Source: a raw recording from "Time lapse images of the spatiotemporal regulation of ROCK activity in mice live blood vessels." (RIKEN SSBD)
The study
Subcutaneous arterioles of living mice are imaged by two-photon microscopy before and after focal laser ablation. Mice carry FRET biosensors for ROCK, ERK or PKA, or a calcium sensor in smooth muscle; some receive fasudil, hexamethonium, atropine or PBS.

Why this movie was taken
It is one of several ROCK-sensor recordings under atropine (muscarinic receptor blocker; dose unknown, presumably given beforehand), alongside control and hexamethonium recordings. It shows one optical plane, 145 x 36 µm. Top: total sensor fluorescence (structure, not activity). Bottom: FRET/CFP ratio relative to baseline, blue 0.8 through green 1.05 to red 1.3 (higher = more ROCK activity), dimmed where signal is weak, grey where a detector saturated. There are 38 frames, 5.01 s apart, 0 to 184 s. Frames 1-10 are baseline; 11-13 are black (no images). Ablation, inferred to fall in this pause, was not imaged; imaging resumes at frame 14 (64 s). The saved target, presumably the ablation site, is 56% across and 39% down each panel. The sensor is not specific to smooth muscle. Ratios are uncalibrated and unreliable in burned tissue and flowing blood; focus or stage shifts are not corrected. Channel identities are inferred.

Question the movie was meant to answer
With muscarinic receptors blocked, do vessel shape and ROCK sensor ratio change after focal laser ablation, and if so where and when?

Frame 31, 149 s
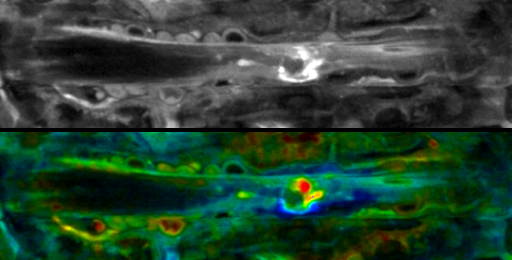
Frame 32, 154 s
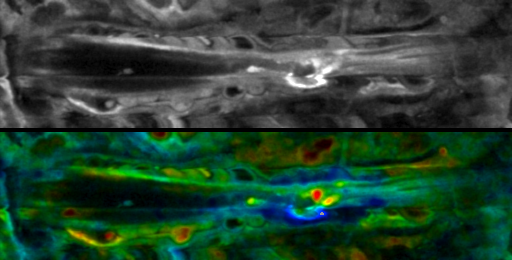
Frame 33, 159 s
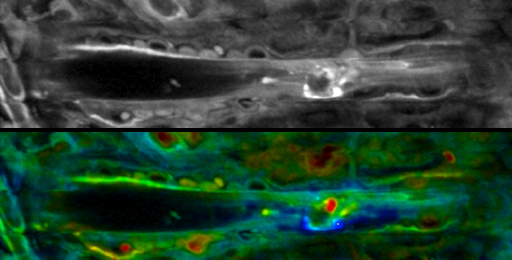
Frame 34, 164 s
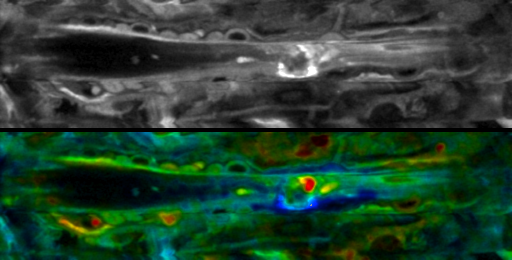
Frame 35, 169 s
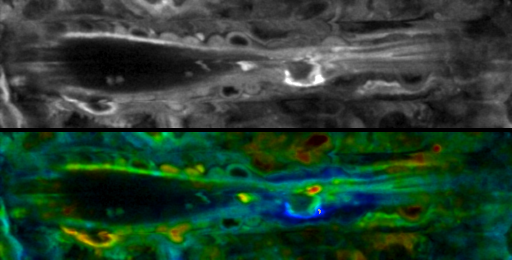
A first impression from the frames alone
Muscle profiles stay rounded and bulging, with raised ratio, around a lumen wider than before injury. Seen: before injury this wall has a smooth outer contour. After constriction it becomes scalloped, and the bumps remain at 149-184 s although the lumen exceeds its baseline width; several bumps still read high. Established: muscle cells normally flatten as a vessel dilates at constant wall volume. Inference: cell shape and lumen width may have separated. Muscle may still bear tension while pressure distends the vessel, may be swollen, or may have loosened from its matrix and neighbours. An elliptical, unevenly reopened lumen could also look wide in one plane.

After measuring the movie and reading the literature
Muscle bumps were there before the injury
The rounded bumps on the reopened vessel wall were already visible before the laser injury and did not grow afterwards; they only became easier to see, for reasons one optical plane cannot settle.

Tests the claim needs and does not have: true lumen area, cell volume, muscle identity and tension. These need volume data, muscle labelling and pressure. Bump height in the other movies was not measured either.

The first reader saw a smooth wall become beaded at constriction and stay beaded around a lumen wider than before. The late picture is real: at 149-184 s the upper wall carries rounded profiles, and the lumen reaches 53-58 pixels at one column in the last three frames, against 27-41 before injury.

The 'smooth before' half fails. With frames registered on a wall nucleus and the wall straightened, the same profiles, beside the same nuclei and bright dot, are visible in 7 of 10 baseline frames. Nor do they grow: mean crest height is 3.9 um before and 3.5 um after at each of two measured bumps, with overlapping ranges. Flattening is suggested at one bump only and may reflect a thinner inner band.

Over the bumps the lumen exceeds its baseline maximum in 4 of 8 late frames at the left bump, 2 of 8 at the middle one and 0 of 8 nearest the wound. The ratio rises at 3 of 3, but only the left bump clearly exceeds other tissue.

The bumps do become clearer: bump-to-valley contrast rises from 0.07 to 0.19 over all frames. Dimming of a bright overlying layer helps explain this for the middle and right bumps. Three results go against it as the full cause: contrast was already up at f28-29 while the layer was still bright; there was little dimming above the left bump; and bump bodies dimmed too. Residual tone or a plane change may contribute.

This could arise from imaging a single plane. Smoothing and the fixed gamma affect contrast, baseline width alone swings by half, and bumps blur when the field shifts. Display processing is constant through the movie, so it would not create a late change by itself. My own frame selection strengthened the contrast and height differences, so all-frame values are given.

By eye, muscle profiles round on constriction in the other vessels. Three of five regain a lumen wider than baseline somewhere; persistent bulging there was seen in 0 of 3. The other two cannot test it.

The nearest paper opened, PMC4188025, images calcium and diameter in mouse arterioles without injury. The source paper was not found. What stays open is one bump that remains convex with a raised ratio beside a widened lumen in four frames.

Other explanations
(1) Residual tone: muscle near the wound has not fully relaxed (about 35% as a contributor). FOR: clearer clefts from f28, before the overlay dimmed; raised ratio, clearest in the left bump; lumen not wider at the bump nearest the wound. AGAINST: no height gain over baseline; ratio rise partly tissue-wide.
(2) Plane change or elliptical lumen (about 35% as a contributor). FOR: baseline width alone varies 27-41 px and bumps blur with field shifts; bump height in one movie plane varies 2.1-5.4 um. AGAINST: f36-38 exceed every baseline frame at x=90-180 except f38 at x=90, in a steady trend.
(3) Swelling (about 5%). AGAINST: bumps do not get taller. Volume was not measured.
(4) Loosening from matrix or neighbours (about 5%). FOR: darker clefts. AGAINST: spacing unchanged; not seen in 3 of 3 informative movies.
(5) Pressure distending a plugged segment can explain the lumen: blood cells are compact blobs rather than streaks in f32-38. Pressure was not measured.
Contributors may coexist.

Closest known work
PMC4188025 (opened, passages read) is the nearest: two-photon FRET imaging of smooth muscle calcium in ear arterioles of conscious mice. Same: live mouse arteriole, ratio sensor, diameter changes. Differs: calcium not ROCK, no injury; the passages read do not treat muscle cross-section shape. PMC7383902 (opened, passages read): review of intravital FRET pathology; the passages found mention ROCK only in cancer. PMC9481242 and PMC9138025 (not opened; search results only): optogenetic arteriole constriction; cortical remodelling of smooth muscle. That muscle cells thicken on constriction and thin on dilation is general knowledge, not verified in print here. Nothing is left that I would call new; only the lag at one bump remains open.

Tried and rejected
Template registration on a wall nucleus worked. Lumen widths during closure were ignored. Edge tracking failed on the right in several late frames, so the third bump has no height. Nuclear-hole shape was too focus-dependent: height 1.1-3.6 um at baseline, 1.1-1.7 um late except 3.7 um in f38. Crest detection jumped to outer tissue or blur in some frames (5.4 um in f2 and f6, 5.0 um in f32, 2.1 um in f4), so five baseline (1, 3, 5, 7, 9) and five late frames (31, 33, 34, 35, 37) were selected after viewing; I now give the all-frame means too. My earlier statements that unmasking was about 80% likely and that the bumps flattened went beyond these results and are withdrawn. Not run, for lack of calls: bump height in the other movies, and brightness of the overlay relative to matched distant tissue.

